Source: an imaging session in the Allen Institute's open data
# Running turns up the visual cortex, and eye position gates some of its upper cells

One neuron in this mouse's primary visual cortex answered its favourite picture 48 times out of 48. On another 101 showings of the same picture it answered once. The mouse was running in both cases. The difference was that its eye had turned by a few degrees.

This animal spent an hour alternating between running and sitting still, and when it ran it also held its eye in a different place. Running amplified visual responses at every depth recorded. The eye movement acted mainly on the upper layers, where it switched some cells on and off. Most deep cells tolerated the shift and followed arousal instead. In the higher visual area that was recorded, activity also wore down: it was highest just after a long rest and fell by about a third within minutes, during the runs and the pauses between them alike.

## The circuit and the experiment

Primary visual cortex (V1) receives the retinal image by way of the thalamus. Its excitatory neurons in layer 2/3 pass signals to other cortical areas, including the neighbouring lateromedial area (LM). Those in layer 5 pool input across layers and also project out of the cortex.

Two-photon calcium imaging followed 366 excitatory neurons, about 11 times a second, in one adult male mouse. The "upper" cells lay in V1, 41 at a depth of 69 µm and 160 at 175 µm, corresponding to the top and middle of layer 2/3. The "deep" cells were 58 in V1 at 373 µm and 107 in LM at 371 µm, probably in upper layer 5. Activity here means the summed size of a cell's calcium transients, an indirect measure of firing.

The mouse had been trained to lick for water when a repeating picture changed. On this day the spout was withdrawn and it only watched. The eight natural images were not its training set, but it had seen them in four earlier sessions. Each flash lasted a quarter of a second and was followed by half a second of grey. The image changed 354 times, and 167 flashes were left out. Five minutes of grey screen came before and after, and a short repeated film ended the session.

Of the 366 cells, 235 distinguished the images better than chance. Fewer were well driven, meaning that they also answered more than a fifth of the flashes of their best image in at least one behavioural state. There were 34 such upper cells and 73 deep ones. They made up half of the LM population but only 13% of the cells at 175 µm.

## Running works like a switch

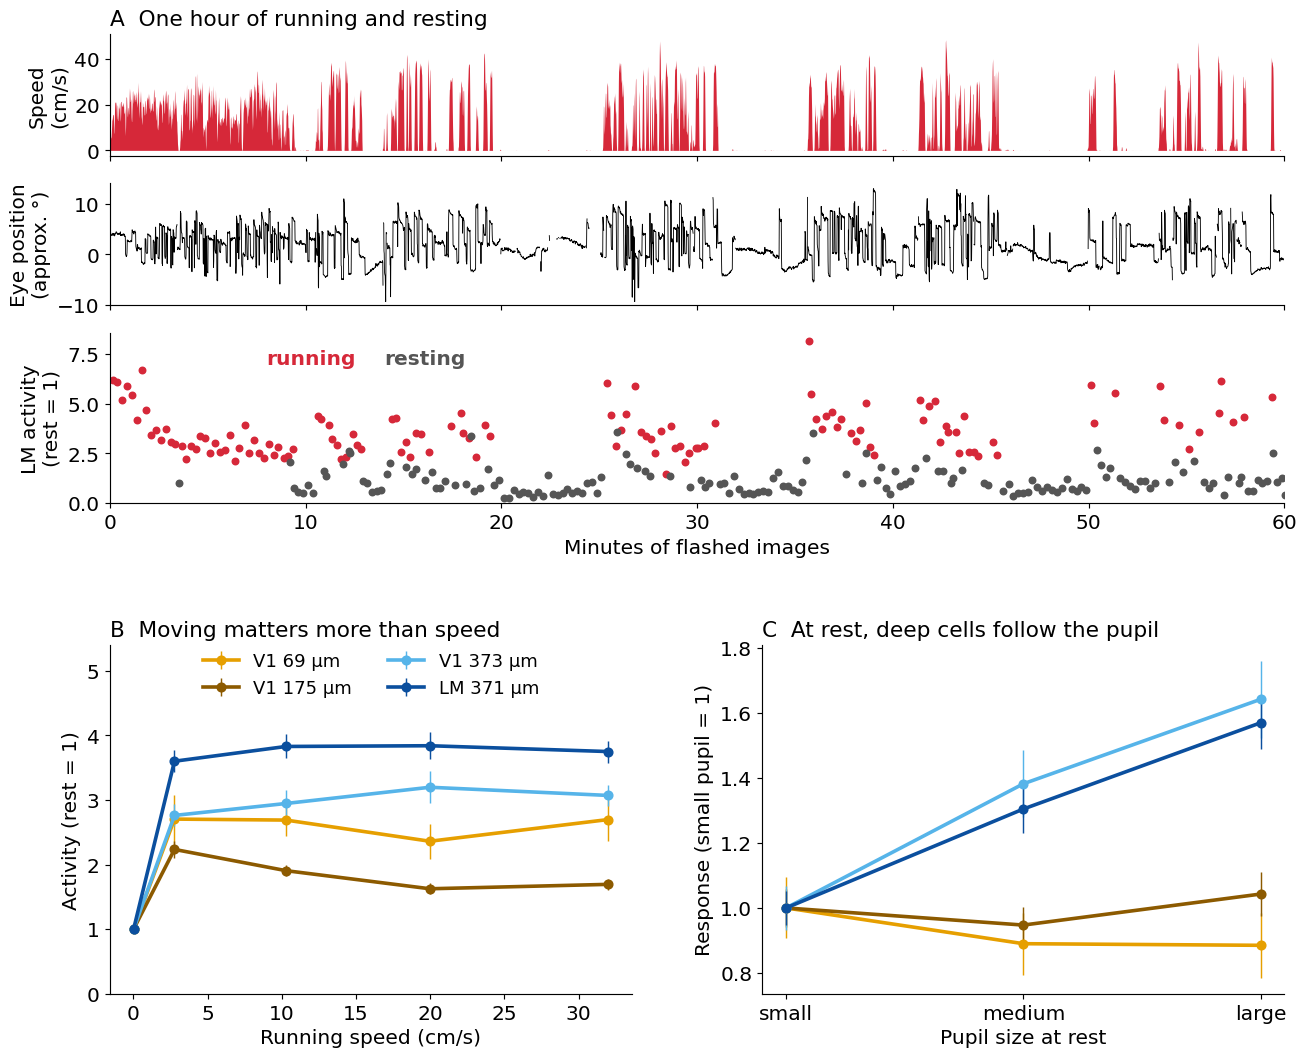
The mouse ran during 37% of flashes, typically at 22 cm/s, and sat still during 53% (panel A). Running multiplied activity by 3.8 in LM and 3.1 in deep V1, and by 2.6 and 1.7 at the two upper depths. Nine in ten deep cells rose, against just over half of those at 175 µm. Speed added almost nothing (panel B). LM was 3.6 times as active as at rest at 1 to 5 cm/s, mostly moments of starting or stopping, and 3.7 times above 25 cm/s. Its activity rose within a flash or two of a start and fell about as quickly at a stop, while the pupil took several more seconds to shrink.

The cells needed something to look at. On the opening grey screen, running raised activity by less than 20% in three of the populations and halved it at 175 µm. With images, the extra activity carried information. LM's activity on a single held-out flash identified the picture 67% of the time at rest and 93% during running, against a chance level of 12.5%. At 175 µm the figures were 50% and 74%. A readout of LM learned at rest scored 90% during running, so LM was sending much the same pattern more strongly.

The deep boost survived comparisons at equal eye position and, reduced to about 1.7-fold, at equal pupil size. Its exact size also depends on the measure. In the fluorescence of well-driven cells, with the glow of surrounding tissue strictly removed, it was about 2.5-fold in both deep populations and at 175 µm, and 1.8-fold at 69 µm. Well-driven upper cells can therefore be amplified as much as deep ones.

Other work suggests a mechanism. Acetylcholine-releasing axons in visual cortex signal whether a mouse is moving more than how fast. Stimulating them does not drive cells by itself, but it enlarges layer 5 responses, reproducing part of running's effect (Yogesh and Keller, 2024, eLife). The deep cells here fit that account. The same stimulation left layer 2/3 responses unchanged, so the upper boost probably has another source. Running also alters local inhibition, in ways that depend on whether there is a visual stimulus (Pakan and colleagues, 2016, eLife).

## At rest, the deep cells follow the pupil

The layers separated more cleanly when the mouse had been still for at least ten seconds (panel C above). Its pupil kept fluctuating, and was 21% wider in the top third of these moments than in the bottom third. With the wider pupil, image-selective cells responded 64% more in deep V1 and 57% more in LM. Both effects exceeded every time-shifted control, and both remained near 50% after allowing for eye position. The upper cells changed by −12% and +4%, neither distinguishable from chance. In fluorescence the split was smaller but in the same direction, about 30% in deep cells against 3% in upper ones.

A wider pupil admits more light, but that should have affected the upper cells too. Pupil size is known to track acetylcholine and noradrenaline activity in cortex (Reimer and colleagues, 2016, Nature Communications). The likely reading is that deep cells feel small changes in arousal, whereas upper cells change little until the mouse moves. No transmitter was measured here.

## A few degrees of eye position gate some upper cells

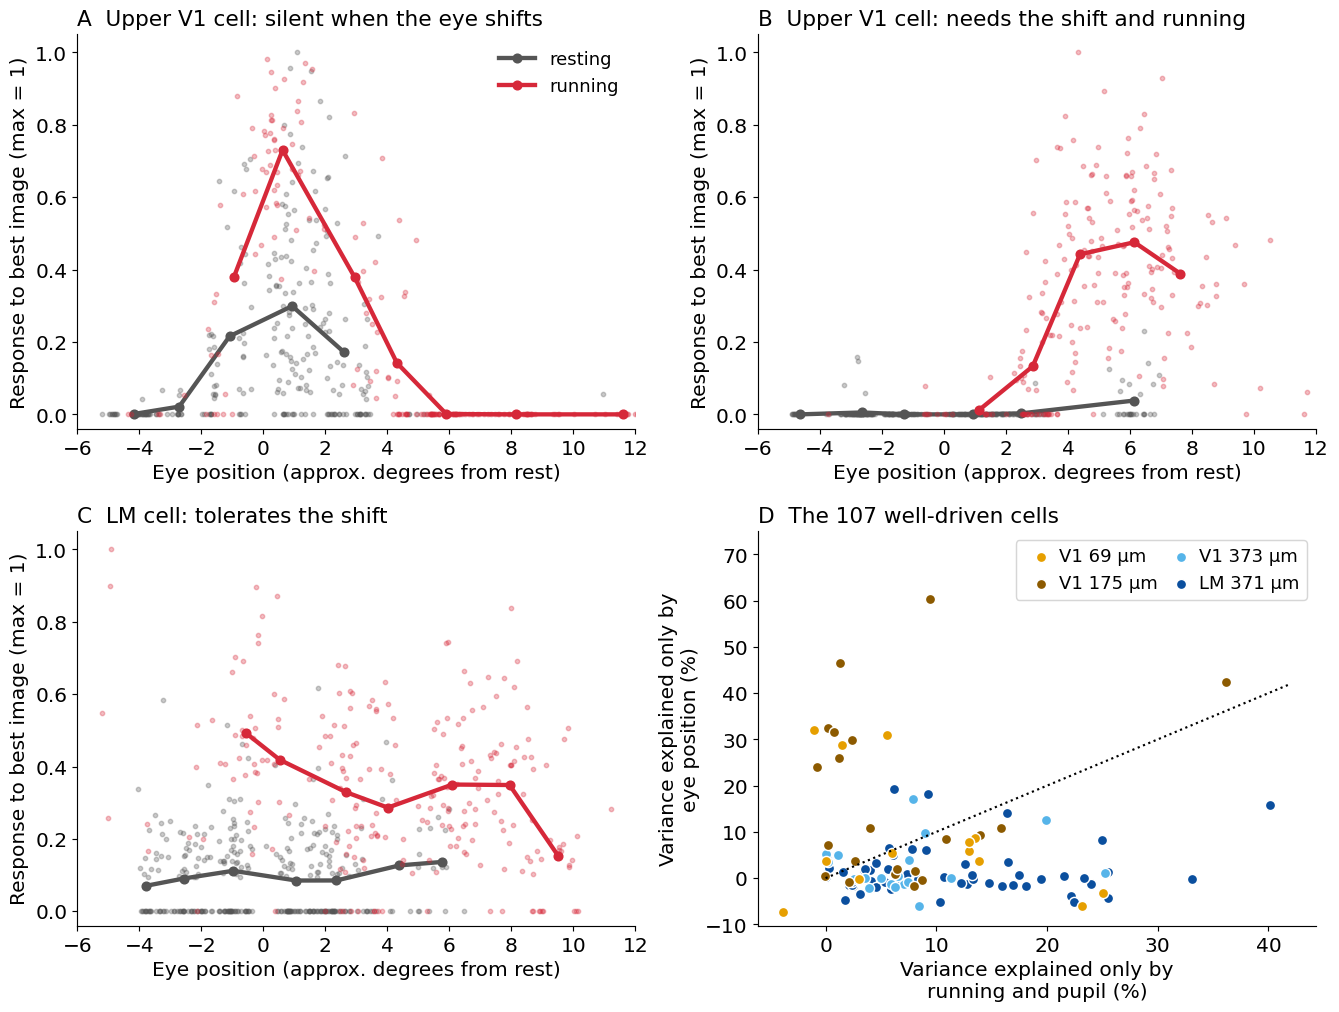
During running the eye sat about 5 degrees to one side of its resting position. It also jumped more often, 9 or 10 times a minute against 2 or 3 at rest, typically by 7 degrees. These angles are rough, being estimated from the size of the eye.

Panels A to C show three clear examples, with one dot per flash. The first is the cell from the opening paragraph, which responded only within a window of eye positions about 6 degrees wide. Inside the window, running more than doubled its response. But running usually carried the eye out of the window, so on average the cell hardly seemed to care about running. The second cell needed both running and the shifted eye. The third, in LM, responded over nearly the whole range.

Among well-driven upper cells, eye position explained on average 13% of the flash-to-flash variation in held-out responses, beyond what running and pupil explained. Among deep cells it explained 2% (panel D). It accounted for more than a fifth of the variation in 11 of the 34 upper cells, a level that only a few of the 73 deep cells approached. Deep V1 resembled LM on this measure, which suggests that the contrast goes with depth and not only with area. The deep cells were not simply noisier, because running and pupil explained somewhat more in them, 10% against 7%. Nor were they wholly indifferent: 26 showed a detectable eye effect, as did 25 of the upper cells. During running, one LM cell answered 14% of flashes at one end of the eye's range and 99% at the other.

The effect was immediate. On 143 occasions the eye jumped between two successive flashes of the same picture while the mouse kept moving. Upper cells responded 2.5 times as strongly on their favoured side of the jump, deep V1 cells about 1.9 times and LM cells 1.5 times. This held whether the favoured position came first or second, so adaptation or slow drift cannot account for it. Allowing for measured brain movement left the eye's contribution intact.

Eye position could even reverse the apparent effect of running. Three upper cells responded less than half as much during running as at rest. At equal eye positions, all three responded 1.5 to 1.9 times more. Three deep V1 cells, in contrast, remained suppressed by running wherever the eye pointed.

The probable cause is geometry. A cell that needs a particular edge at a particular place on the retina loses it when the eye turns. Cells in layer 5 and in LM are generally reported to have larger receptive fields, which would keep the feature in view. Receptive fields were not mapped here, so a direct signal about eye position remains possible, as does a difference in which part of the picture each population viewed.

## Preferences hold over time better than over eye position

Of the 107 well-driven cells, 101 had the same best image in the first and second half hour. Across all image-selective cells, including weak ones, 80% did, compared with 87% for interleaved samples of trials. Preferences drifted little.

Moving the eye did more to the upper cells than half an hour did. During running, 29 of 34 kept their best image between interleaved samples, but only 20 kept it between the two ends of the eye's range. For the 73 deep cells the counts were 63 and 59, with LM steadier than deep V1.

Neighbours were no more alike than distant cells. Beyond 20 µm and out to several hundred, neither image preference nor shared fluctuation depended appreciably on distance in any population. Cells that did not distinguish the eight images were often visual nonetheless: 47% of them followed the film reliably, as did 48% of the image-selective cells. All this fits a finely intermingled population in which each cell waits for a rather specific feature that eight pictures may never supply.

## A second population fires in the gaps

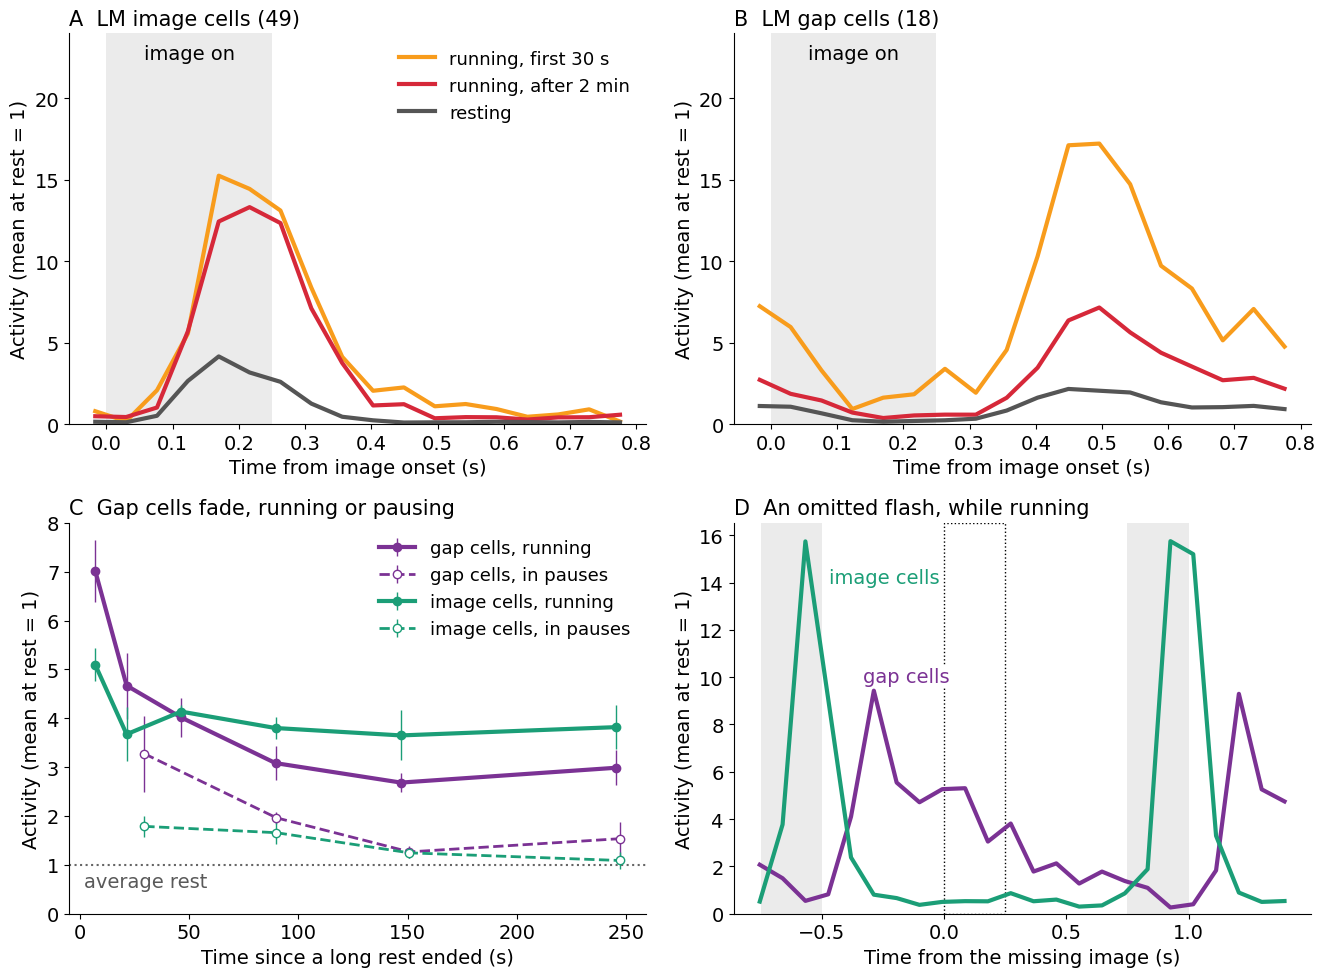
During running, 125 cells were reliably more active during the flashes than between them. Another 43, or 12% of all cells, did the opposite. These gap cells occurred at every depth. LM had 18, which produced a quarter of its activity during running.

LM's image cells peaked about 0.21 seconds after a picture appeared, and its gap cells about 0.21 seconds after it vanished (panels A and B). The two groups differed in what they reported. Of the 49 image cells, 41 reached half their maximum for just one picture. The typical gap cell did so after three of the eight, though a third of them did so after only one. The first group mostly signalled which picture was present, and the second, less specifically, that a picture had gone.

Compared with its activity on a long grey screen, the median gap cell fell to just under half during a picture and rose almost fourfold afterwards. That pattern suggests inhibition during the image followed by a rebound, although excitation by the image's disappearance could also contribute.

In this task, inhibitory VIP neurons are known to ramp up when an expected familiar image is omitted, and much less for novel images (Garrett and colleagues, 2020, eLife). LM's gap cells, taken together, did not ramp. During running, their activity carried on through the missing flash and dwindled (panel D). Only about 1% of all cells rose reliably above both their ordinary flash and gap activity during omissions while the mouse ran. At rest 13 cells did, or 4%, but each population as a whole merely returned to about its grey-screen level. With these pictures from outside the training set, the excitatory populations gave little sign of signalling a broken expectation.

## LM starts each active spell high and then fades

LM's activity over the hour forms a sawtooth, visible in the first figure. Six spells of stop-and-go running followed a rest of at least a minute and lasted more than two minutes. In their first 30 seconds, LM's activity during running was 4.8 times its resting average. After two minutes it was only 3.3 times. This fall of 31% was the average of declines in all six spells (p = 0.004).

The mouse was not flagging. It ran faster late in a spell, 24 against 19 cm/s, and its pupil was slightly wider. Allowing for speed, pupil, eye position and brain movement left a fall of 33%.

The decline was not peculiar to running. In the pauses between runs, LM fell from 2.4 times its resting average in a spell's first minute to 1.4 times after two minutes. Running kept its advantage over those pauses, 1.7-fold early and 2.1-fold late. The fast boost thus stayed intact, riding on a slower swell of activity that subsided.

During running, gap cells lost the most, 49%, over one to two minutes (panel C above). They started the next spell higher again in five of six cases, which argues against bleaching of the indicator. Image cells lost 16%, which was not reliable on its own. Giving weak and strong cells equal weight narrows the contrast to 37% against 26%. The three V1 populations fell by 11 to 25%, less consistently.

One observation hints at the cause. The mouse had already run for about two minutes on the grey screen when the images began. LM nevertheless started high and then fell by half, and deep V1 by 62%, while the upper cells lost less than 10%. Running alone had apparently not brought on the decline. My guess is that strong visual activity itself tires the deep circuit, through synaptic depression or slow adaptation, and that the weak responses of a long rest let it recover. A burst of alertness at the start of each spell, and at the first pictures, could produce the same shape. Six spells cannot separate the two.

## The cortex keeps marking changes after the mouse stops braking for them

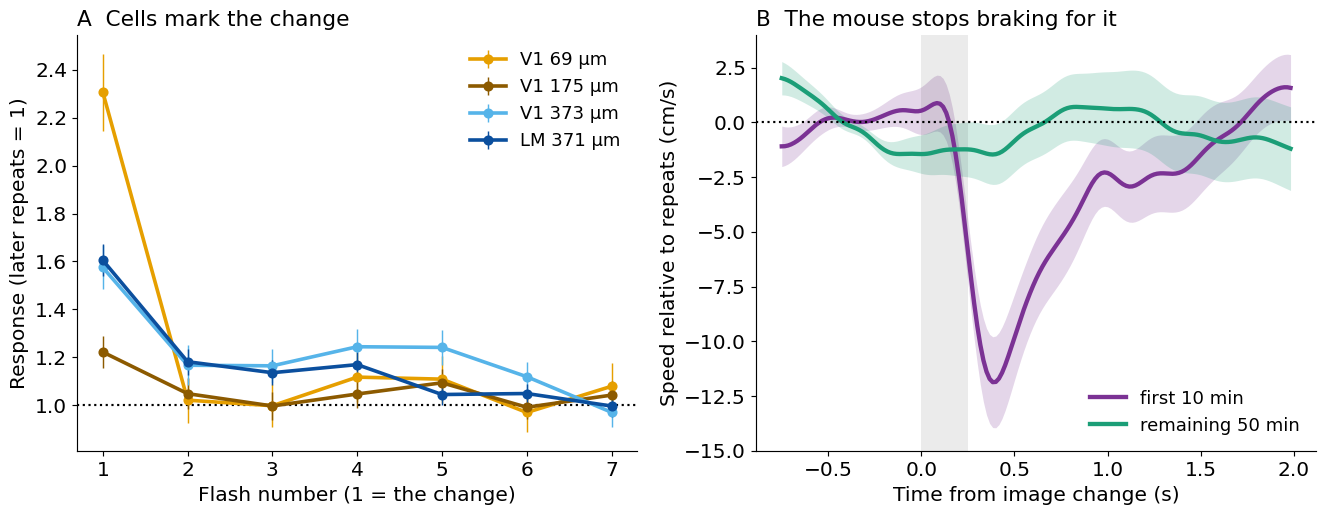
A changed picture drew a larger response than later repeats of the same picture (panel A). The advantage was 1.6-fold in both deep populations and was mostly gone by the second flash. The two upper populations, only about 100 µm apart in depth, were the extremes: 2.3-fold at 69 µm and 1.2-fold at 175 µm. The shallow result rests on few cells, though 11 of the 12 selective image cells there showed an advantage. It was present at every depth during both rest and running. Adaptation of the inputs carrying the repeated picture would be enough to explain it.

At first the mouse reacted too (panel B). During its opening ten minutes of nearly steady running it braked after changes, losing 8.8 cm/s from a speed of about 21, as if preparing to lick a spout that was not there. Over the remaining 50 minutes, when it ran in short bursts, the slowing was 0.7 cm/s, indistinguishable from none.

LM's advantage for changes during running was 1.55-fold in the first period and 1.54-fold in the second. The most superficial V1 cells did lose some of theirs, from 3.1 to 2.0, but kept a clear signal, while the small advantage at 175 µm nearly vanished, from 1.4 to 1.1. The information was thus still present in visual cortex when the behaviour disappeared. Presumably circuits further on stopped acting on a signal that no longer brought water.

## What to take from one mouse

This is one session, with one field of view per population and no upper-layer recording in LM. The mouse chose when to run and where to look, so all the relations are correlations, and the fading activity and the loss of braking were noticed in the data, not predicted.

Within those limits, what looks like a single effect of running had three parts. A fast amplification reached all depths. A slow decline, clearest in LM's gap cells, ran through each active spell whether the mouse was moving or pausing. A small turn of the eye switched about a third of the well-driven upper cells on or off, while most deep cells, especially in LM, went on reporting much the same picture.

